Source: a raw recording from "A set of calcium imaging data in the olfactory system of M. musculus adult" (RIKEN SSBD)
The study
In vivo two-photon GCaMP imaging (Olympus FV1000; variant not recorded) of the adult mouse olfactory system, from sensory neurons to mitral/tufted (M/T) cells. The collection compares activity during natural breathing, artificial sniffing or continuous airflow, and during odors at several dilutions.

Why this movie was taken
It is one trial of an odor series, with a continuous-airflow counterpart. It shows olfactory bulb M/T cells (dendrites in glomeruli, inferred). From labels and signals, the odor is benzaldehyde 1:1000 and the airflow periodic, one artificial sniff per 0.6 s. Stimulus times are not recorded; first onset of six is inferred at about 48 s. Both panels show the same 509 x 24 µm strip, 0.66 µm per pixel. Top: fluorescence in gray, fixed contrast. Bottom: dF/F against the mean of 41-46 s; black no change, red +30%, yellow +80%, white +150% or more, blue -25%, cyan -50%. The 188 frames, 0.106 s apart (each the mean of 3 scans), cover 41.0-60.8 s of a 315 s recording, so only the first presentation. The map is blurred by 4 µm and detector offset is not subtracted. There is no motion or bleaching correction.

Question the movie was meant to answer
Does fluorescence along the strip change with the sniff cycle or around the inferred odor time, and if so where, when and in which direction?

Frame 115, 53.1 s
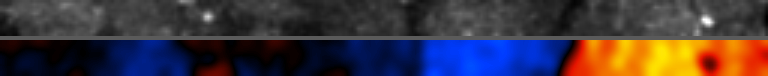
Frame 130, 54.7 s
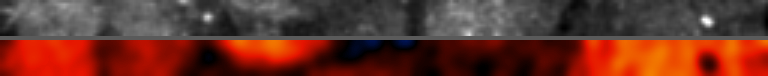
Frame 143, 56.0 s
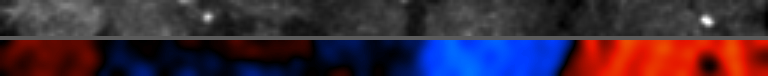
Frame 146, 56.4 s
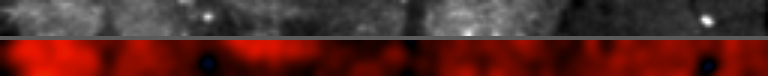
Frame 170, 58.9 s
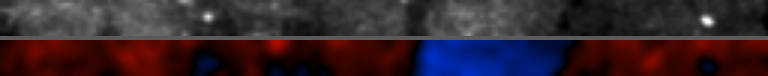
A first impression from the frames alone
A neuropil with no visible sniff rhythm before odor carries an inverted sniff ripple as its odor signal fades. Seen: before odor this neuropil stays near baseline while its neighbours cycle. From about 53 s it crests when they are low (53.1, 54.9, 56.8, 58.5, 60.2 s) and drops as they rise (56.1 to 56.4 s). Inference: airflow-driven glomeruli may inhibit these tufts on every sniff, which would show only when odor has lifted calcium off a floor. Odor may therefore reveal hidden lateral inhibition rather than create a new rhythm. Differently timed receptor input, or sniff-locked tissue or blood-volume changes, could do the same.

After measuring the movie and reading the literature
Odor gives quiet bulb region a late rhythm
In one odor presentation, a patch of a mouse's olfactory bulb that barely followed the air pulses began, a few seconds into its odor response, to brighten once per pulse roughly when its neighbors dimmed (13 of 14 cycles); whether inhibition or late excitation causes this is untested.

Tests that would settle the cause (receptor input or glutamate imaging, GABA block, stimulus times, the other five presentations) cannot be run here. What follows concerns one region in one presentation.

Each artificial sniff drives calcium up and down in the left glomeruli and the large one. The region to the right hardly takes part before odor, apart from a weak in-phase ripple that is probably spill. From about 52.7 s it brightens once per sniff, roughly when its neighbors dim: 13 of 14 cycles, against 0 of 12 before odor. Its size is 9-10% of fluorescence, far above shuffled data. In the continuous-airflow control, odor raises the same region but 0 of 14 cycles carry the ripple; one subregion matched in 5 of 14. Motion is about 0.02 pixel by registration, and the inert spot ripples by a smaller fraction. Averaging three scans, or folding of a faster pulse, could not easily produce a phase-stable ripple confined to this area, though raw scans were not seen.

The reader proposed that odor lifts calcium off a floor and so reveals a constant lateral inhibition. Four cycles at 50.3-52.1 s speak against its simplest form: fluorescence was already 27-42, yet antiphase amplitude was at most 0.7; three later cycles in the same fluorescence range gave 2.5-3.2, and an injected ripple of equal relative size was recovered in 4 of 4 early cycles. The comparison is small and was chosen after seeing the trace. On the other side, once present, the ripple tends to grow with fluorescence (rho 0.53, p = 0.051), as the floor idea would predict.

I favour a late-in-sniff odor response (about 0.45). The first two odor transients peaked about 0.15 s after the expected large-glomerulus peaks, later crests at 0.33-0.35 s. That these form one drifting response is inferred; the phase was lost in between. Late inhibition is nearly as good (about 0.33): after removing spill, the trough coincides with the peak of a left glomerulus, and waveform shape does not decide.

The likely source, Iwata et al. 2017, could not be opened; its title makes odor-dependent sniff phases expected. The nearest paper opened, PMC6597857, already reports that sniff-locked suppression appears in GCaMP only when ongoing fluorescence is high. PMC8059884 shows that glutamate input itself varies in latency and over sniffs; timing changes with adaptation are known but much smaller. What remains possibly new is the late start of the ripple within one sustained response, on 4 against 3 cycles.

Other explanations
1. Sniff-locked inhibition of raised calcium that becomes effective late in the response: about 0.33. For: corrected trough falls 0.10-0.14 cycle after the clock zero, the same moment as G1's peak at 0.11-0.12, and amplitude tends to follow F after 52.5 s (rho 0.53, p = 0.051). Against: the large glomerulus is no stronger when the ripple is (28.5 units at 50-53 s, 24.9 at 53-56.5 s). An uncorrected single-sine fit put the trough before the neighbor's peak; correction removed that, so I do not count it against inhibition.
2. The reader's version, constant lateral inhibition unmasked as soon as odor lifts calcium off a floor: about 0.10. Against: 4 of 4 early cycles with F 27-42 lack the ripple that 3 of 3 later F-matched cycles show, and an equal injected ripple would have been detected in 4 of 4. Only 4 early cycles, so weakened, not excluded: equal early excitation could cancel it.
3. Early in-phase or intermediate excitation cancelling a later component: about 0.07. Subtracting the pre-odor in-phase part leaves 1.9 units at +139 deg at 50-53 s against 4.6 later, so cancellation explains only part.
4. Motion, focus, blood volume, detector undershoot, averaging or aliasing: about 0.05. See artefact numbers; undershoot should also appear before odor beside the same bright glomerulus (0 of 12 cycles).

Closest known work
Nearest opened: PMC6597857 (opened in part). Same: GCaMP6f inhalation-locked suppression of M/T cells seen only when ongoing fluorescence is high, and diverse mitral latencies. Differs: single inhalations at 0.25 Hz, somata; the passages read show no ripple that starts late within a sustained response.
PMC8059884 (opened in part): glutamate input to M/T cells varies in latency and changes over successive sniffs; suppression usually accompanied by glutamate suppression. Differs: no such near-antiphase ripple in passages read.
PMC7378796 (opened in part): sniff-locked phases of OSN, tufted and mitral cells; mitral and tufted phases differ. Differs: no odor-induced late onset in passages read.
PMC4672005 (opened in part): response timing shifts with dilution and adaptation. Differs: awake spiking, milliseconds rather than 0.2 s.
PMC10957668 (opened in part): review, M and T cells fire at different respiratory phases; nothing on this effect in passages read.
Not opened: PMC5179112, PMC3610170, PMC8578712. Iwata 2017 unavailable.
Left as new: only the late start of the ripple within one sustained response at matched fluorescence (4 early against 3 late cycles).

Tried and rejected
Clipping and colour map (agree). Motion and drift. Multiplicative change, by the inert spot. Chance rhythm. Detrending as source (stable). Low sensitivity early (injected ripple found 4 of 4). Projection, averaging, excerpting: each frame is a mean of 3 scans at 9.44 Hz; signals at 7.78 or 11.1 Hz would fold to the sniff frequency, attenuated to 0.20 or 0.14. A heartbeat locked that closely to the sniffs, absent from neighbors and before odor is unlikely, but the raw scans were not available. The map's 4 um blur cannot invert phase over a region more than 70 um wide. The excerpt holds one of six presentations and its 41-46 s baseline does not affect the gray trace. Trough timing and rise fraction as tests of inhibition against excitation: inconclusive. Gap and edge as background: rejected, they carry in-phase spill.

